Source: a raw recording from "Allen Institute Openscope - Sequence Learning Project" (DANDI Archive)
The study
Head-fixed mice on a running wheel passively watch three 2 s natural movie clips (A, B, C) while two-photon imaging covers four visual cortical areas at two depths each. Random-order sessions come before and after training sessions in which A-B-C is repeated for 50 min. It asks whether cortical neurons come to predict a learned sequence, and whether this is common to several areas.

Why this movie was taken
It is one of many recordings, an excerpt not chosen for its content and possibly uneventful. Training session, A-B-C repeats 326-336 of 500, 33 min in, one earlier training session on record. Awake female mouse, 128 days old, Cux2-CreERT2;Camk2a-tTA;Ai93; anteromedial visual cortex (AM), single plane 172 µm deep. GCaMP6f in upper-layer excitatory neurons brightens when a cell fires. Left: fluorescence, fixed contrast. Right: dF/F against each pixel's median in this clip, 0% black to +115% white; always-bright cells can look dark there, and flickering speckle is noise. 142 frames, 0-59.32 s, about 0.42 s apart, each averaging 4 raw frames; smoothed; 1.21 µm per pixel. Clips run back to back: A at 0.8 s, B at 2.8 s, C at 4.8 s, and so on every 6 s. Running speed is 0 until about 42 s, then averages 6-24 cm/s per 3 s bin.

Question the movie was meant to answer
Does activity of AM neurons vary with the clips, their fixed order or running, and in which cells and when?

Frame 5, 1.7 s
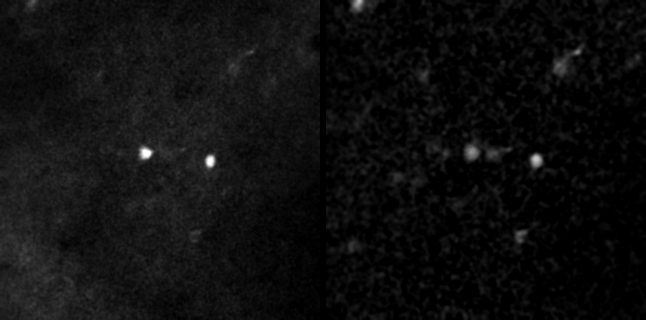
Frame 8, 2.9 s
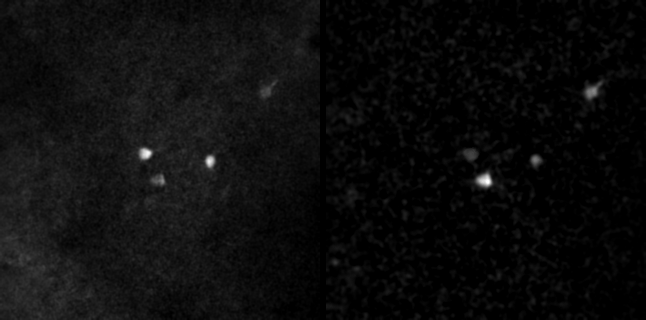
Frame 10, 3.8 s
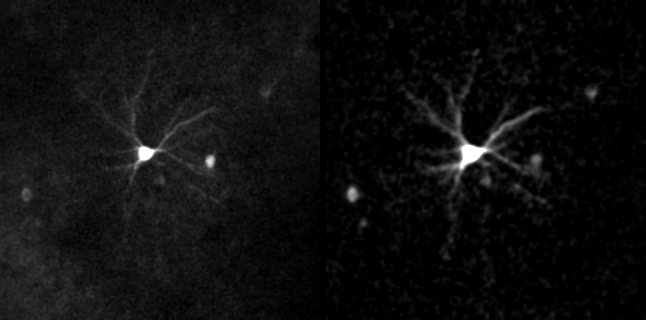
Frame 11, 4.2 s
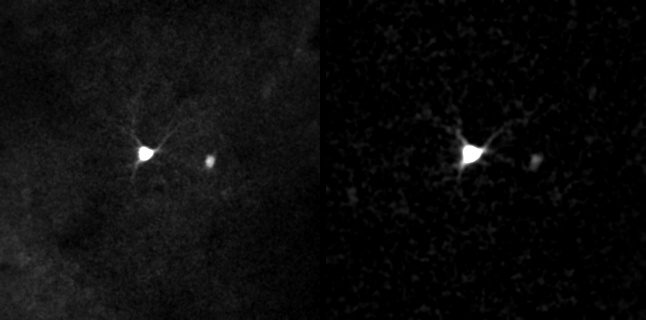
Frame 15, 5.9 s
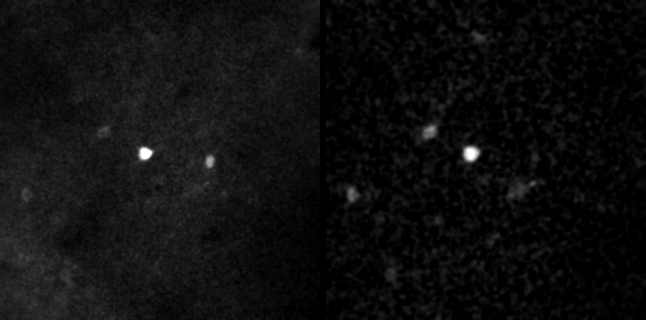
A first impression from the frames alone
The lower neighbour's two C-related firing moments seem to come every third repeat and not in the same C. Seen: firing at the C-to-A switch at 0.4, 18.9, 36.6 and 54.7 s, about 18 s apart (three 6 s repeats). Firing about 0.6 s into C came at 11.4, 29.4 and 47.5 s, also 18 s apart and in different Cs from the first set. The remaining Cs had no clear response, with a weak rise at 5.5 s and another weak one early in the C of 52.8 s. The notes list these as preferred moments but miss the spacing. The stimulus period is 6 s, so it cannot by itself give an 18 s pattern. Inference: a slow excitability or arousal cycle, or adaptation lasting more than one repeat, may gate which C input reaches threshold, so the cell would respond at a subharmonic of the stimulus. With seven events noticed after the fact, chance is a serious rival.

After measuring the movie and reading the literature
One neuron's every-third-repeat pattern, probably chance, unsettled
In one minute, one mouse visual neuron's seven clear responses to film clip C fell in an every-third-repeat order; the same neuron did not do this in a minute sampled the day before, so chance is the likelier reading but is not proven.

The test that would settle this, the neuron's activity over all 500 repeats with pupil size, cannot be run on these excerpts. What follows concerns one cell, about ten repeats.

Seen: the neuron below the left bright soma is real, and its seven clear C responses are where the first reader put them, late in C at 0.4, 18.9, 36.6 and 54.7 s and early in C at 11.4, 29.4 and 47.5 s. Seven of ten Cs had a clear response, in perfect three-repeat order. Two weaker early responses spoil the order if counted (p 0.24). The cell also fired around the A-to-B switch in each of the first six repeats.

Is the order more than chance? Shuffling repeats says it is unusual for this cell (p 0.0007), and dropping any one repeat leaves p at 0.031 or less, though the first six repeat blocks alone give 0.065. Correcting for choosing this cell gives 0.0145 at lag 3 and 0.0475 over lags 2-4. Frame averaging biases that statistic: a repeat is 14.29 frames, so repeats three apart line up better, and simulated cells without order pass at lag 3 12% of the time instead of 5%. Smoothing largely removes the bias; corrected p is then 0.035-0.085 at lag 3 and 0.105-0.21 over lags 2-4, but 0.003-0.01 among reliably driven ROIs. Averaging could therefore strengthen the pattern, but could not create it from equal responses. A one-minute excerpt can also show a run that a session would not.

The same cell on day 127 responded in 3 of 9 tested full Cs, three in a row, with early and late firing together in two, then in none of the next six. So neither the spacing nor the either-or rule was present in that minute; a state peculiar to day 128 remains possible. On day 126, in random order with the mouse running, 5 of 6 complete Cs exceeded every A, B and grey presentation, but B was shown only twice. C preference there preceded training.

Other cells: field mean and mean of other ROIs show no 18 s rhythm. Against my reading, reliable ROIs in four training movies show more lag-3 hits than expected even after smoothing (9 of 79; 15 of 74); overlapping ROIs make this hard to interpret.

Conclusion: real responses and a real order in this minute; cause untested. Chance about 70%, cell-specific slow state about 15%. Nearest opened paper, PMC8397750, already describes precisely timed, variable movie responses in V1; only the three-repeat order would be new.

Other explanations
1. Cell-specific slow state or adaptation over several repeats, giving a three-repeat cycle (about 15%). For: shuffle tests above. Against: day 127. Mechanism untested.
2. State shared with other cells: arousal, vascular (about 7%). For: lag-3 p<0.05 in 12 of 48 reliable ROIs over four training movies, partly the sampling bias; after smoothing still 9 of 79 (0.5 s) and 15 of 74 (0.8 s), about 4 expected. ROIs overlap and share shuffles, so this is not a clean count. Against: field mean without the cell has autocorrelation 0.04 at 18 s, mean of other ROIs -0.02, correlations with the cell -0.04 and -0.08. Pupil not available.
3. Early and late inputs competing by refractoriness (about 3%). For: r -0.36 in main. Against: both in one C twice on day 127.
4. Sampling or averaging (about 4% as the sole cause). It inflates lag-3 block correlation (repeat is 14.29 frames; misalignment 0.14 frame at lags 3-4, 0.29-0.43 at lags 1-2) but cannot remove responses: identical simulated ones peak at 0.36-0.56 in every repeat.
5. Motion, duplicate frames, bleed-through (1% or less). Shifts 0.3 px or less, bright-neighbour r 0.22-0.28, but r 0.42 with the local neuropil ring; the result is the same without subtraction. No duplicated frames.

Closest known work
Nearest opened: PMC8397750 (passages read). Mouse V1 responses to repeated natural movies are sparse brief episodes with stable timing and variable gain, with high trial-to-trial variability. Same: precise preferred moments with variable success. Differs: V1, 30 trials per session; no every-third-repeat order in the passages read.
PMC10619982 (passages read): visual neurons including AM-PM have several movie-fields. Same: several preferred moments per cell. Differs: no repeat periodicity in the passages read.
PMC10849505 (one passage returned): multi-day sequence training in V1 L2/3. Differs: no subharmonic in that passage.
PMC10781645 (abstract only): ultraslow oscillations in entorhinal cortex; different structure, not stimulus-locked.
PMC5187367 (abstract only): subharmonics in human flicker EEG; different scale.
Left as new, only if real: a three-repeat order in one AM neuron over one minute.

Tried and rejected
- My first statement that there is no lag-3 excess is withdrawn. In main the all-ROI scan is near null (mean z 0.07; 5% below p 0.05), but LM had 12% of ROIs (4 of 80 below 0.01) in that scan, and reliable ROIs over four movies show an excess.
- Block correlation with frame hold: biased toward lag 3, so p values of checks that use it are somewhat optimistic. The window-mean test of C only (p 0.001; best lag 0.007) does not use it.
- Day-127 lag-3 statistic (p 0.98): weak, as only three Cs responded; I rely on the counts in a check.
- In 0.8 s-smoothed data 6 main ROIs have lag-2 p<0.05 and 5 have lag-3, so lag 3 is not unique in that field.
- Spectrum: global and neuropil traces are coarsely quantised; rerun on means.
- A check stopped with a script error; spectrum rerun in a check.
- Searches on subharmonics, slow states and adaptation: no matching single-cell case.

